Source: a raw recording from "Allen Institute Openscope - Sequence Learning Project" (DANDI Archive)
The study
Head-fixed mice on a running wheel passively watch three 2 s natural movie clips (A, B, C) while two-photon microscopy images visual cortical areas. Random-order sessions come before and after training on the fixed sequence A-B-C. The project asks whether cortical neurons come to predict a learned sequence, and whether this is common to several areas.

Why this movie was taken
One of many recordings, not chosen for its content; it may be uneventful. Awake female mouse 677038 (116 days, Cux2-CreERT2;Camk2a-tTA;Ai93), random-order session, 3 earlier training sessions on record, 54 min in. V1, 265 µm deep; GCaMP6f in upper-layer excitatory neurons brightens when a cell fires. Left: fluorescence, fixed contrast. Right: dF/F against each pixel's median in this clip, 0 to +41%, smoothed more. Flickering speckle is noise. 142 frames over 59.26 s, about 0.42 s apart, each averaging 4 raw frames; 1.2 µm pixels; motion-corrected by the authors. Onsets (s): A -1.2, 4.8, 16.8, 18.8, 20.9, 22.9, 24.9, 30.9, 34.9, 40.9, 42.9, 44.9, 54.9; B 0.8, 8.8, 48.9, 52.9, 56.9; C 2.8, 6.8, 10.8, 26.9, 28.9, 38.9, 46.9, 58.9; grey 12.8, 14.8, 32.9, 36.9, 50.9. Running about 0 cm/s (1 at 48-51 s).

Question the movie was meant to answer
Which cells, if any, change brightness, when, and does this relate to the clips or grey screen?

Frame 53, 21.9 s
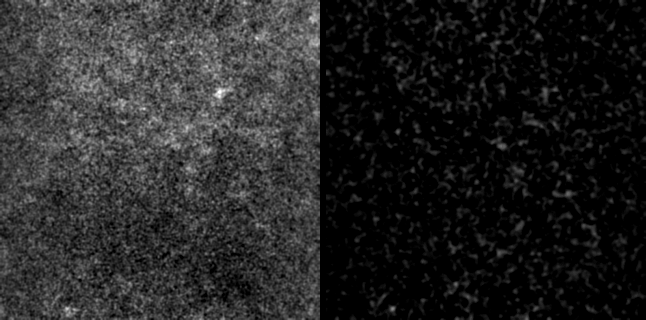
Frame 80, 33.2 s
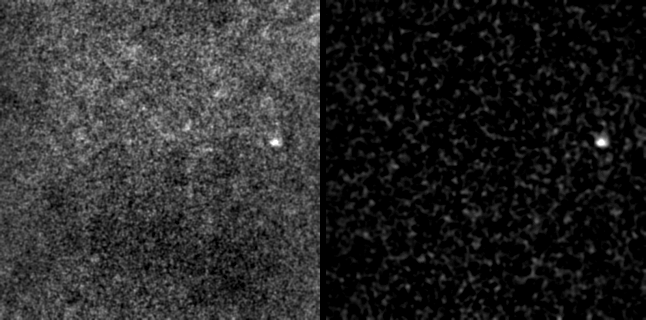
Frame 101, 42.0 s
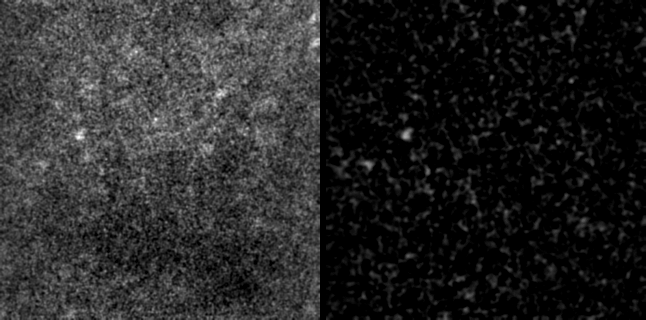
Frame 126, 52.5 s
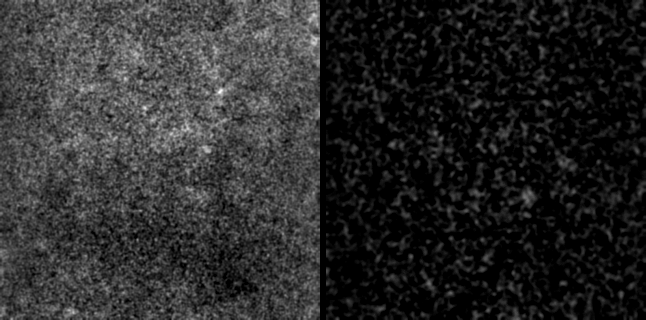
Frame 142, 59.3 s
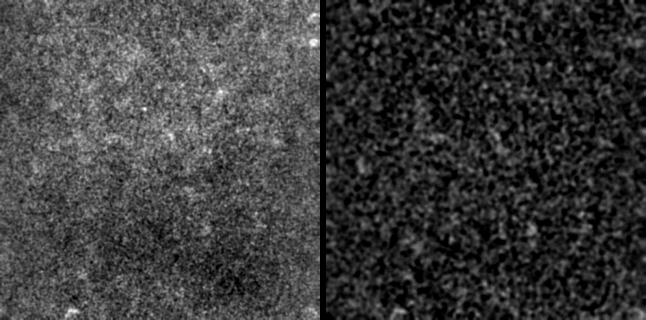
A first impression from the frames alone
Which neuron answers A may depend on what came before the A or run of As: the partner after grey or B, the left-side cell after C. The notes record that different cells carry different showings of A but offer only drift, eye position or variable recruitment. Sorting showings by the preceding screen gives a pattern. The partner flashes 0.4-0.7 s into the A at 16.8 s (after grey), the four As that continue that run, and the A at 54.9 s (after B). It is silent at all three As that follow C (4.8, 30.9, 40.9 s) and at the As continuing the last of these runs (42.9, 44.9 s). The left-side cell does the reverse: it answers 30.9 and 40.9 s (after C) and, more weakly, 42.9 and 44.9 s, and is silent in the run that began from grey. Exceptions: the left-side cell was not reported at 4.8 s (after C), and at 34.9 s (after grey) both cells are weak at best. If training cycled A-B-C, C to A is the familiar transition and grey or B to A is not, so this bears on the project's question. It is a post hoc hypothesis from few transitions and is confounded with slow drift, since the showings of each kind cluster in time.

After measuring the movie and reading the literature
Two neurons answer different showings of one clip
In this one-minute recording two mouse visual neurons answered different showings of the same clip, but only six separate episodes bear on whether earlier images decided which one, the pattern was not seen again in five other recordings, and its cause was not tested.

What could not be tested comes first: eye and pupil data and the rest of the session are not in hand, so the cause of this pattern is open, and the simplest version of my own alternative, smooth drift, was not borne out.

The first reader's description holds for two cells in one movie. The partner of the steady cell answers 6 of 7 showings of A in runs begun after grey or B, the seventh weakly, and 0 of 5 in runs begun after C. The left cell answers 4 of 5 in C-begun runs, missing 4.8 s, and none of the other 7 clearly. The signals come from separate somata. Motion and axial shift do not explain them. Display clipping makes a few peaks lower bounds.

Whether context is the reason cannot be told from this excerpt. The immediately preceding screen is not enough: A following A is answered oppositely in the two runs, and of 8 cells active at such showings only the two chosen ones split so. Memory of what preceded the run remains possible. It rests on six runs, where the best attainable is first of ten splits, p=0.1, with cells and rule picked afterwards. Of 5 cells that answer A three or more times, one separates fully.

Five other movies give no repeat. Two show the same field. The partner answers no A in either, being inactive or out of plane; the left cell answers one A, on day 109, after grey and while the mouse ran, not the A after C. Across 18 movie-clip combinations, responses are not clearly more alike when the preceding clip is the same: 9 positive, z 1.39. An earlier version with 16 positive, z 4.50, was produced by subtracting a window that carries the previous clip's own response.

Measurements against my reading: the partner turns on, off and on in step with context; the C/non-C split stays first of ten without both cells; neighbouring runs are not more alike than distant ones. Since neighbouring runs always differ in context here, this design cannot separate the two. I therefore keep episode-to-episode variability of sparse V1 cells, about 75%, as inference, and give run-level context about 10%.

The nearest paper I opened, PMC8397750, reports brief V1 movie responses with stable timing and variable gain. Expectation and global context can alter V1 (PMC9981605, PMC12803279). No paper on this dataset was found. All A showings of the full session, sorted by run and modelled with gaze and time, would decide it.

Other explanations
1. What preceded the run (C versus grey/B) gates which cell answers. For: partner 7 of 7 against 0 of 5 (one weak); first of 10 splits. Against: 6 runs; left cell misses 1 of 5; 1 of 5 reliable A cells separates; 0 of 5 other movies; on day 109 the left cell's one A response (18.6%, 10.8 s, mouse running) follows grey and the A after C gives 1.5%. About 12%.
2. Immediately preceding screen alone (ordinary stimulus history). Against: A-after-A showings get opposite answers; population test null. About 3% as a full account.
3. Learned C-to-A expectation. Needs a before/after comparison, which cannot be made: the partner is inactive in the pre-training movie. Repeated A is equally untrained in both runs yet answered oppositely. About 3%, inside rival 1.
4. Motion, z-shift or bleed-through from the steady cell. Against: checks. About 2%.
5. Gaze or pupil state lasting several seconds. Part of the preferred class; untestable here.
6. Slow monotonic drift. Not supported by the lag test, and the partner returns at 54.9 s.

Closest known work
Nearest: PMC8397750 (passages read). Mouse V1 answers to a repeated natural movie are short episodes (about 0.6 s) with stable timing and variable gain, differing between episodes of one neuron. Same: brief, time-locked answers whose gain varies. Differs: week-to-week emphasis, one continuous movie, no sorting by preceding clip. Left as new: only the alignment of two cells with run context, which is unproven.
PMC8397766 (passages read): movie responses drift across sessions; trial-to-trial variability substantial; pupil size correlates with gain (r=0.31 for movies). It found large eye movements rare, which counts somewhat against the gaze account. Differs: no context test.
PMC9981605 (passages read): V1, GCaMP6f, larger gain for unexpected gratings; adaptation plus expectation. Differs: gratings, many trials, no run-level gating of which cell answers.
PMC12803279 (passages read): global/local oddball in V1; about 10% of active pyramidal cells show deviance detection. Same: longer-range context can matter. Differs: controlled oddballs, not clips.
PMC10849505 (abstract only, a check, not opened): multi-day sequence learning in V1 layer 2/3, activity at omitted stimuli.

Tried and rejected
- First ROI detector missed the partner, its positive control; replaced in a check (67 ROIs, finds both cells).
- Immediate-predecessor similarity with pre-onset subtraction: 16 of 18 combinations positive, Stouffer z 4.50 on recomputation. This would have favoured context, but the subtracted window is itself driven by the previous clip (z 5.73). Without subtraction 9 of 18 are positive (z 1.39); late window 9 of 18 (z 1.62); pre-activity regressed out 10 of 18 (z 1.30). For A in the main movie, unsubtracted p=0.11. Rejected as an artefact of subtraction, with a small positive remainder not excluded.
- Smooth drift: lag test went the other way.
- Motion, z-shift, duplicates, field brightness: none explains it.
- Other movies, cells with >=3 A responses: 0 of 54, 0 of 155 and 0 of 19 in three movies; 3 of 50 and 3 of 180 in two. Two LM cells pass a 'C-only' cut but also answer grey-preceded A, so neither is a clean case.

